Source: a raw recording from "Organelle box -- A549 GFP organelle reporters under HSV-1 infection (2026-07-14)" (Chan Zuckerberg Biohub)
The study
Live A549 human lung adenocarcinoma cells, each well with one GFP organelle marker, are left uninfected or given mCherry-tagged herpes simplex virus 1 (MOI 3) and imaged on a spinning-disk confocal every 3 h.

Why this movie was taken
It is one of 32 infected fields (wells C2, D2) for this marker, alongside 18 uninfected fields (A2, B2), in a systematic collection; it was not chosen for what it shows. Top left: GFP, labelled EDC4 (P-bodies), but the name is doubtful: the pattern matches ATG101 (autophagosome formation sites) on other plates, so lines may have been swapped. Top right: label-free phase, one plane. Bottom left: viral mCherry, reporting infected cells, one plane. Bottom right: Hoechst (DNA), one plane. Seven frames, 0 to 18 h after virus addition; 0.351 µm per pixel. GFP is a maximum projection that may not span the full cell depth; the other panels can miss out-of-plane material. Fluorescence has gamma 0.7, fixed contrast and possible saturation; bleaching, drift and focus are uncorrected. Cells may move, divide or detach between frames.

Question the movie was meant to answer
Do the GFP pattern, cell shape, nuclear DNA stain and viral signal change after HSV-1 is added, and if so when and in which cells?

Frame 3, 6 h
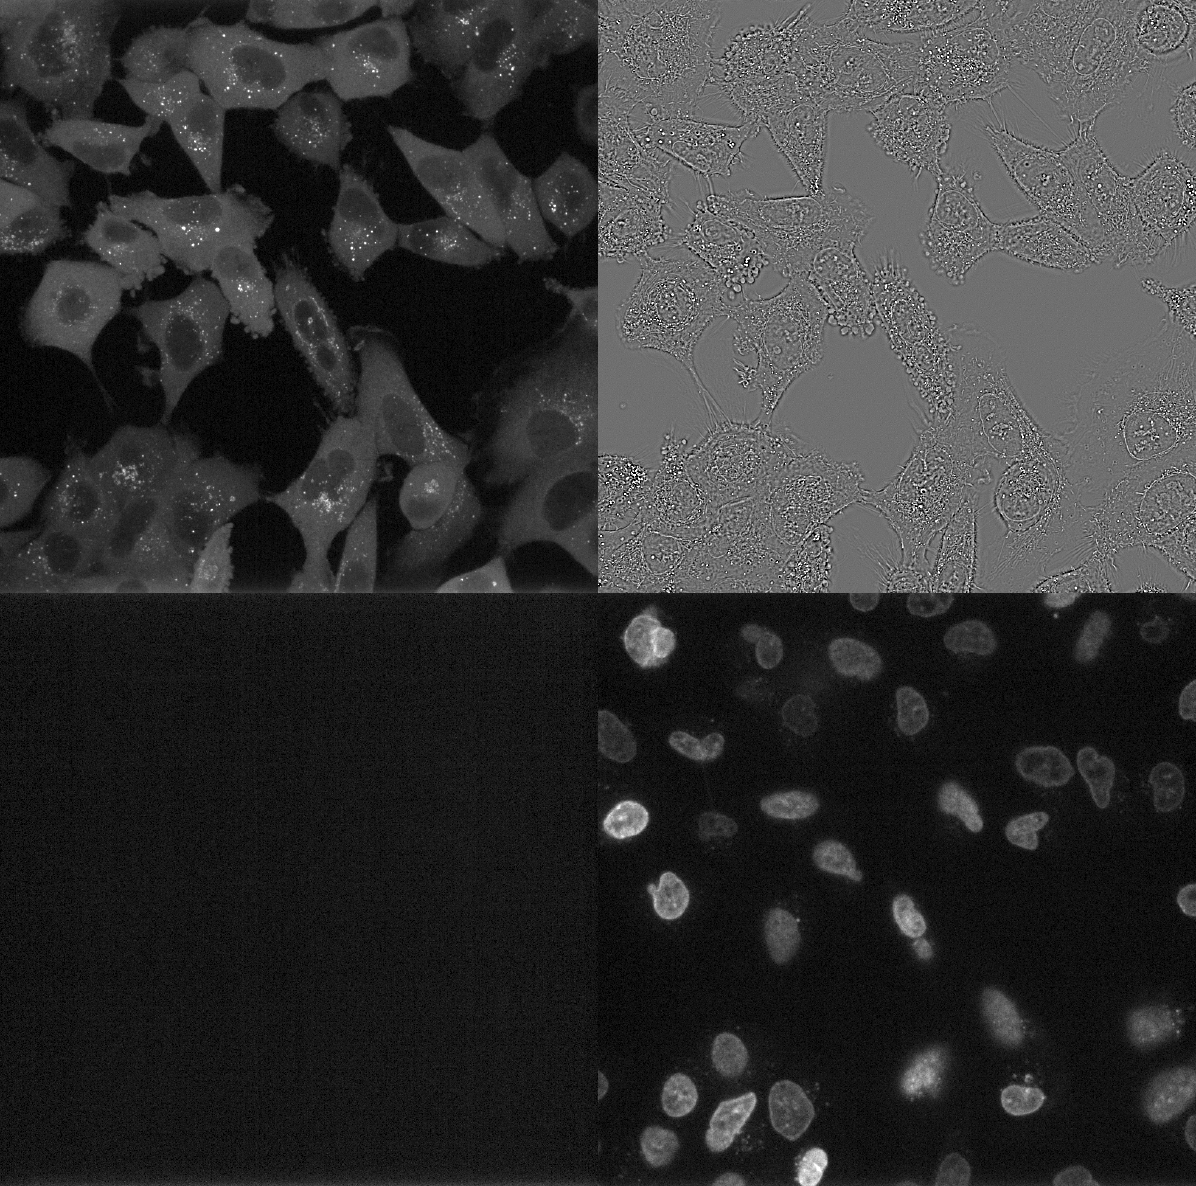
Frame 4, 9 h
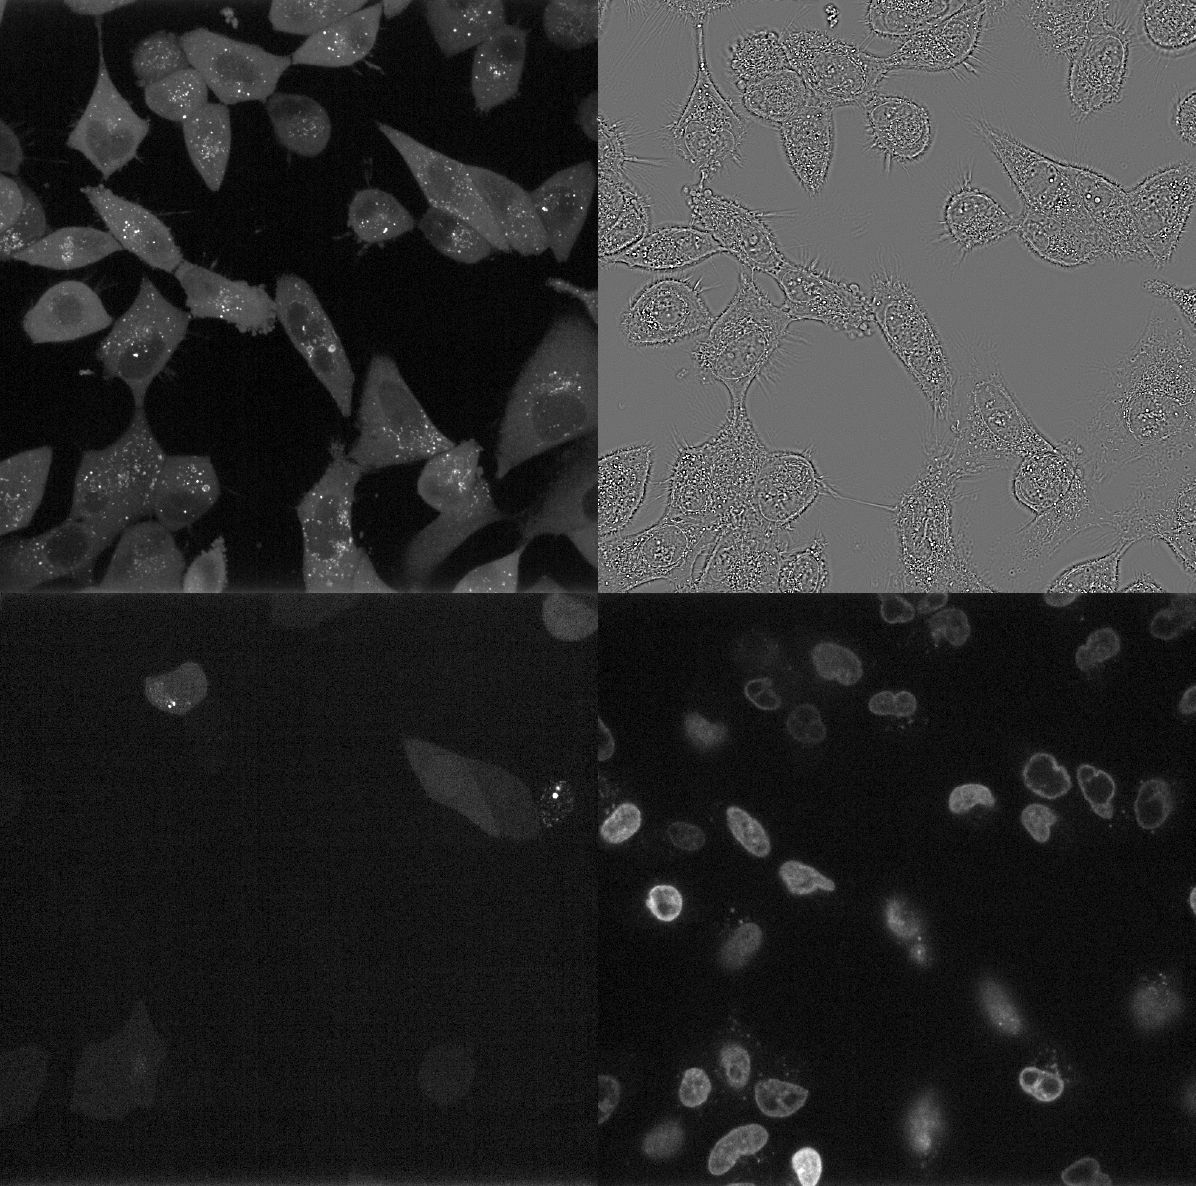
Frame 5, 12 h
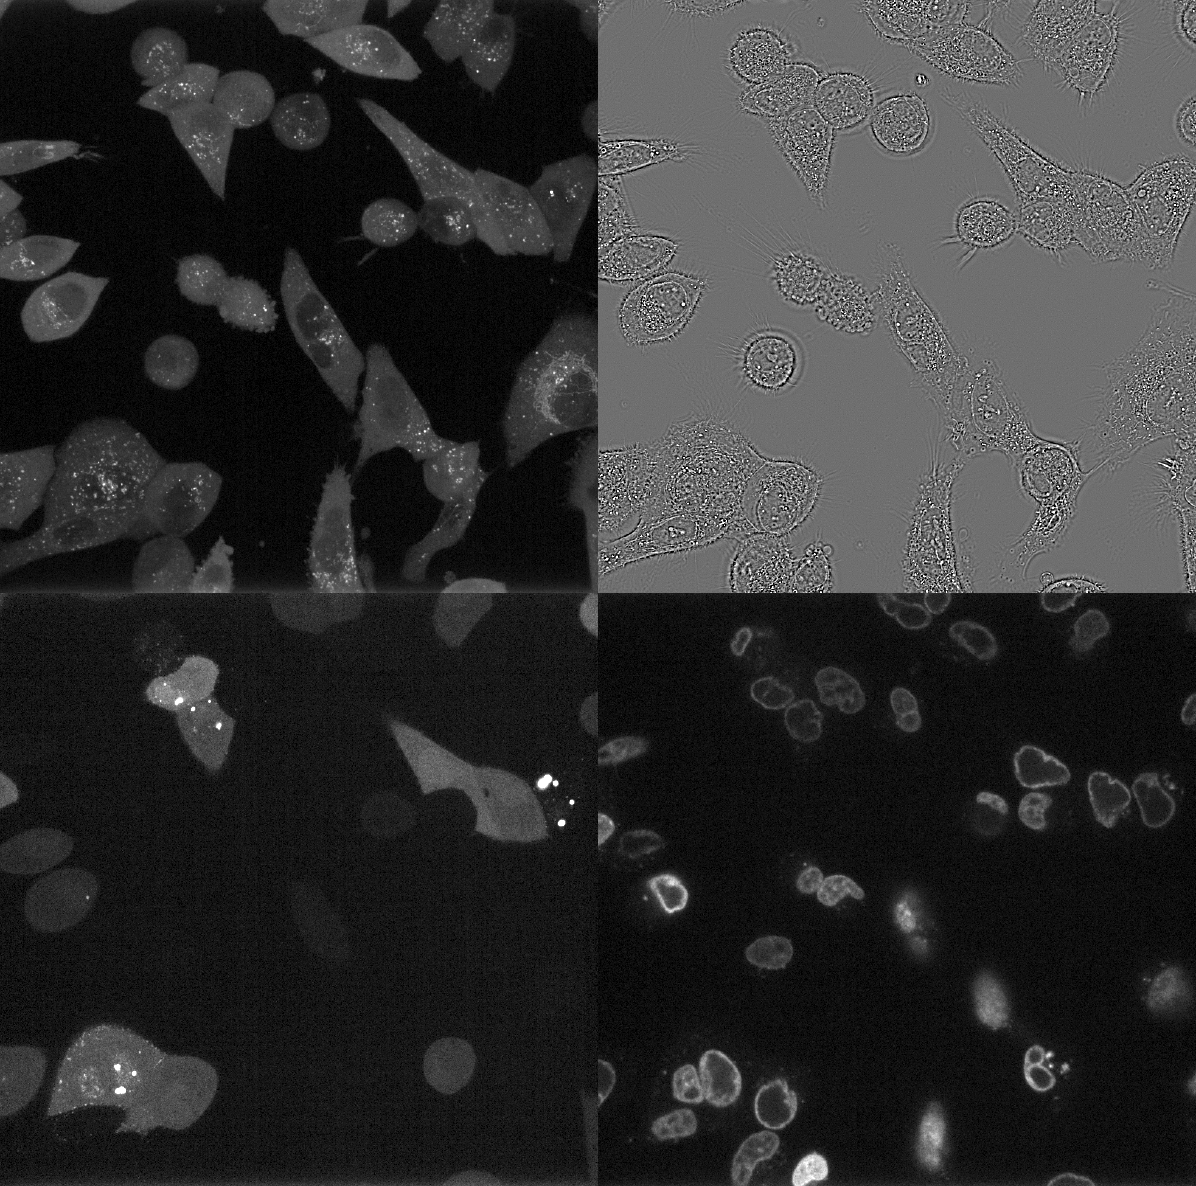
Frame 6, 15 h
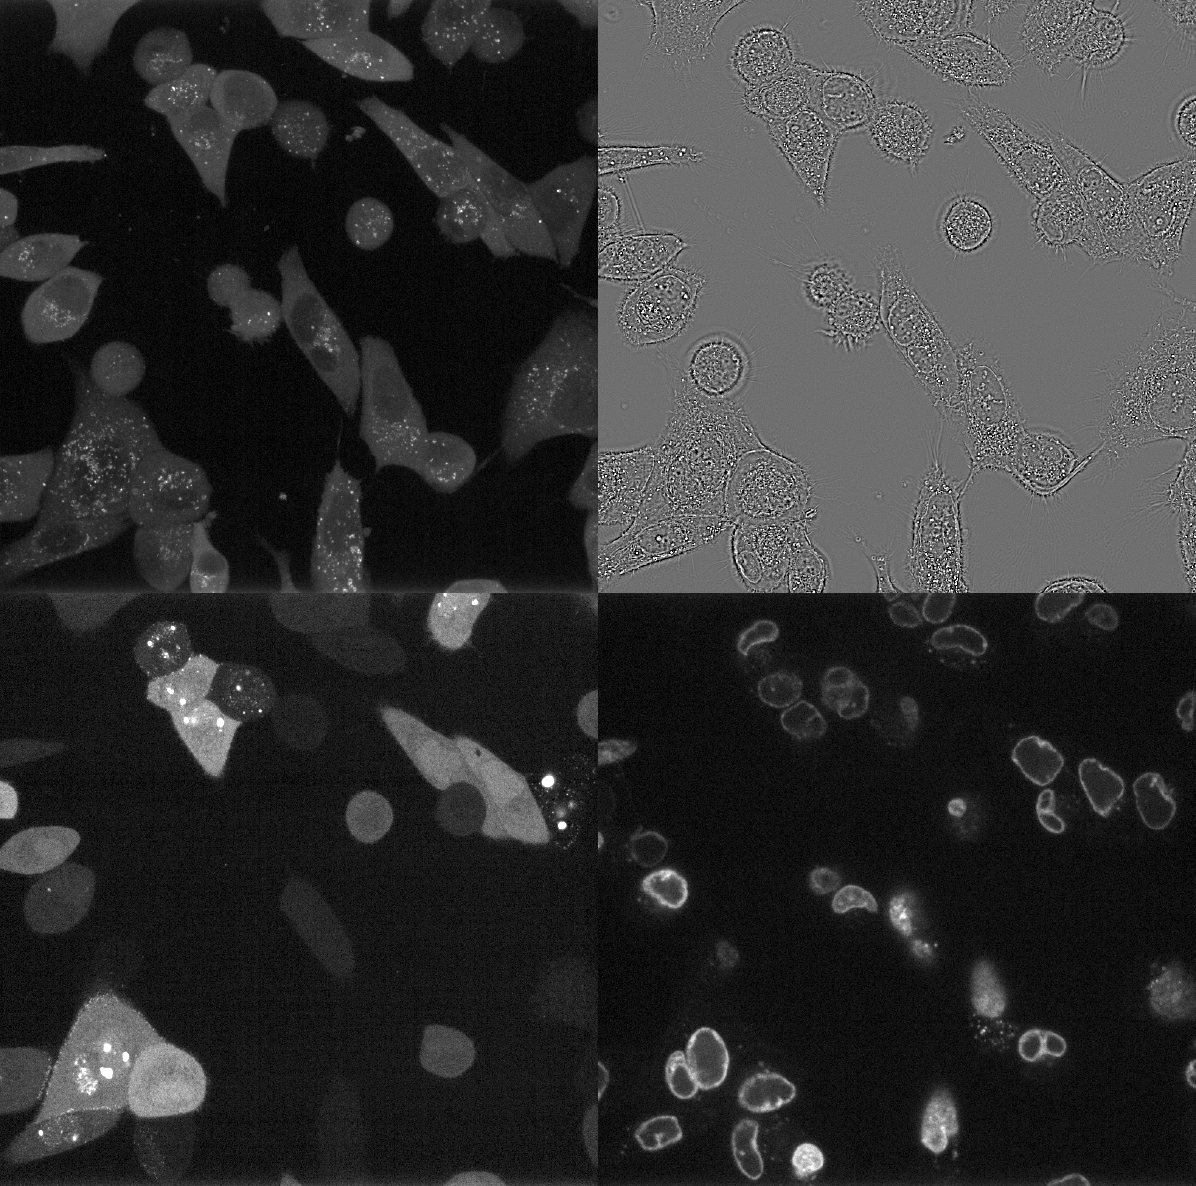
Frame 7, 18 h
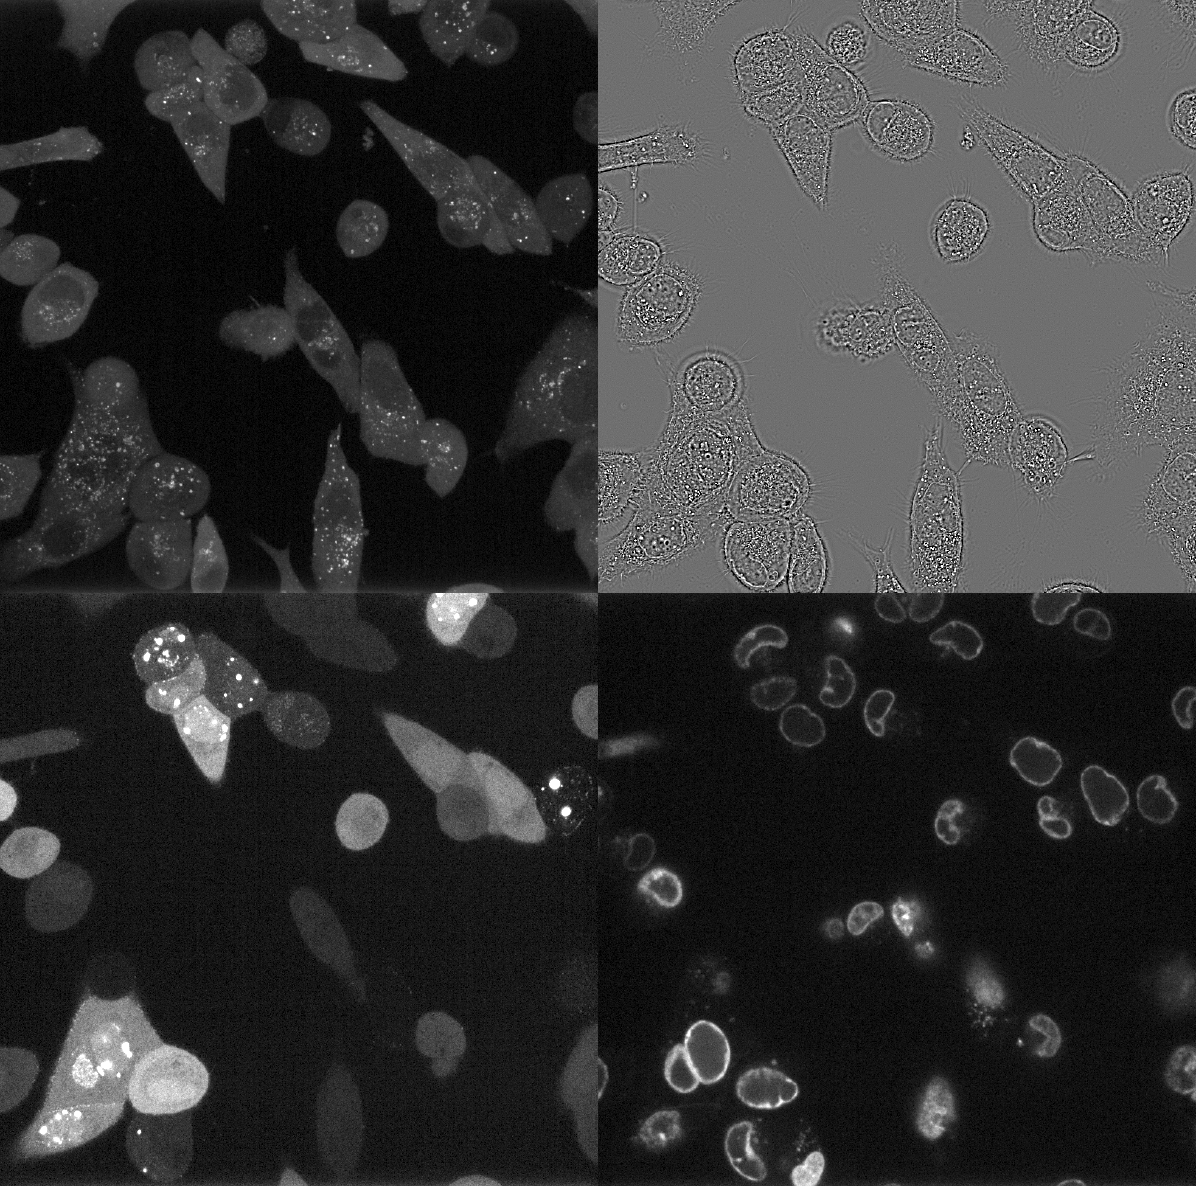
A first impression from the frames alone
A thread-like GFP network appears in one cell at 12 h only. Seen: GFP traces a dense thread network at 12 h, while only puncta are evident in the neighbouring time points. The cell has no clear mCherry at 12 h and is very faint at 15 h. Known: P-bodies are granular and phagophore initiation sites are usually punctate, so neither candidate marker predicts extended threads. Inference: the GFP protein may briefly bind mitochondria, ER tubules or filaments near the onset of detectable viral expression, or the marker may be something else altogether.

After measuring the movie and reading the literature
GFP dots become threads in three infected cells
In three cells across four herpes-infected movies, a GFP-tagged protein that is normally in dots lit up a web of fine threads around the nucleus near the time the virus's red signal became visible, and in the two cells with a later frame the web was gone three hours later.

What is missing comes first. There is no organelle dye, no z-stack, no confirmed marker, no count of cells and no blinded reading. Two uninfected movies were opened, and automated detection failed. That the virus causes the change, and what the threads are, is therefore untested.

The observation itself is real. At 12 h a large cell at the right edge of the main field shows a mesh of GFP threads around its nucleus, with single threads across it; at 9 and 15 h the same cell has only dots. Neighbours in that frame look ordinary, so display or splicing did not make it. The maximum projection could stack threads from different depths, or miss them at other times. A line detector gives 36, 125 and 61 px at 9, 12 and 15 h, but 82 px at 18 h, when only dots are visible: it also responds to dots.

Clear networks occur in three of four infected movies, one cell each, in both infected wells. A second cell has a branched network at 15 h but not at 12 or 18 h. A third goes from dots through worm-like pieces to concentric threads, in the last frame. Weaker worms occur in a few more cells. The fourth infected movie has none that is clear. Neither control shows such a network, but one control cell has faint strands, and a texture score did not separate it from a clear infected cell.

All three networks lie within about one frame of mCherry becoming visible. In the main cell the 12 h signal, 3.0, is not clearly above the 9 h value, 1.8, then rises to 13.5. In the second the series is 10.1, 7.1, 18.7, 49.1, the first two probably contaminated by neighbours. In the third it is 1.2, 10.9, 58.5. This match was noticed afterwards, many cells reach onset in the same hours, most of those show no threads, and some weaker cases were already bright. It is suggestive only.

The nearest paper opened reports microtubules, mitochondria and endosomes rearranging around the Golgi at the HSV-1 early-to-late switch (PMC7948757); another reports branched mitochondria (PMC9262197). The scaffold may thus be known. What I did not find in print is this punctate GFP protein briefly labelling it.

The first reader's observation stands; 'one cell only' is true of this field, not of the dataset. Transience is supported in two of two cells with a later frame. Binding to mitochondria, ER or filaments is untested. Imaging every few minutes with organelle dyes, full stacks and sequencing of the line would decide.

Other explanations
1) General stress or rare spontaneous labelling, not virus-specific (about 25%). For: faint strands in one uninfected cell; 2 controls only; no frequency comparison. Local texture score of that control cell (0.19) equals that of the clear C_2_15 cell (0.19), so that number does not separate them; the distinction is visual. Against: no extended network seen in either control.
2) Threads present all along but out of projection range or masked by diffuse GFP (about 12%). For: projection may not span the cell; cells retract and diffuse GFP falls. Against: puncta of the same region visible at 9 and 15 h without threads; D_2_2 goes puncta, worms, threads.
3) Rows of puncta, elongated phagophores or tubulated endosomes rather than a continuous scaffold (about 15%). For: worms and loops in several cells; the line detector also scores puncta. Against, in the main cell: continuous threads and a dense mesh.
4) Imaging artefact, such as bleed-through or splice (about 3%). Against: mCherry near background at 12 h, no threads in Hoechst, neighbours normal.
Mitochondria as the scaffold: no support from phase. GFP-phase texture correlation is about 0 (|r| up to 0.05), but phase is one plane, GFP a projection, and the test had no positive control, so it decides nothing.

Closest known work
Nearest, PMC7948757 (opened at passages): in HSV-1-infected fibroblasts microtubules form thick bundles around the juxtanuclear region from stage 2 to 3, and early endosomes, mitochondria and microtubules rearrange around the Golgi at the early-to-late switch. Same: perinuclear reorganisation near late expression. Differs: the organelles themselves were stained; no P-body or autophagy-initiation marker in the passages read. Left as new: this GFP protein briefly labelling threads, in three cells.
PMC9262197 (opened at passages): mitochondria become elongated and highly branched, sometimes one network, in infected U2OS cells. Differs: lasting change seen in mitochondria, not brief labelling by another marker.
PMC5850386 (abstract only): alphaherpesvirus cytoskeleton review.
PMC6206470 (abstract only): BoHV-1 capsids with endocytic tubules, as described for HSV-1; a candidate scaffold.
PMC11760219 (abstract only): autophagy components artificially targeted to mitochondria.
PMC13544240 and PMC9931213 (abstracts only): ATG13:ATG101 binding to membranes and ATG9A, a possible route. No paper found with EDC4 or ATG101 threads in HSV-1 infection; the search covered titles and abstracts only.

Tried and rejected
Three whole-field thread detectors: they fired on cell edges and crowded puncta and did not rank the visible thread cells first, so no frequency or infected/control statistic is claimed. The cell-by-cell detector peaks at the threaded frame in the three clear cells (main 125 against at most 82; C_2_15 68 against at most 9; D_2_2 93 against at most 60) but is nearly blank for the weaker fourth cell (0 at its thread-like frame 6), so it misses weak cases and separates main and D_2_2 only modestly. Local texture score: does not separate the faint control cell from a clear infected one. GFP-phase and GFP-Hoechst correlation: uninformative. mCherry-onset cells were not counted formally; by eye there are many per field, with threads in one or a few. A third control was not opened, as all five openings were used.

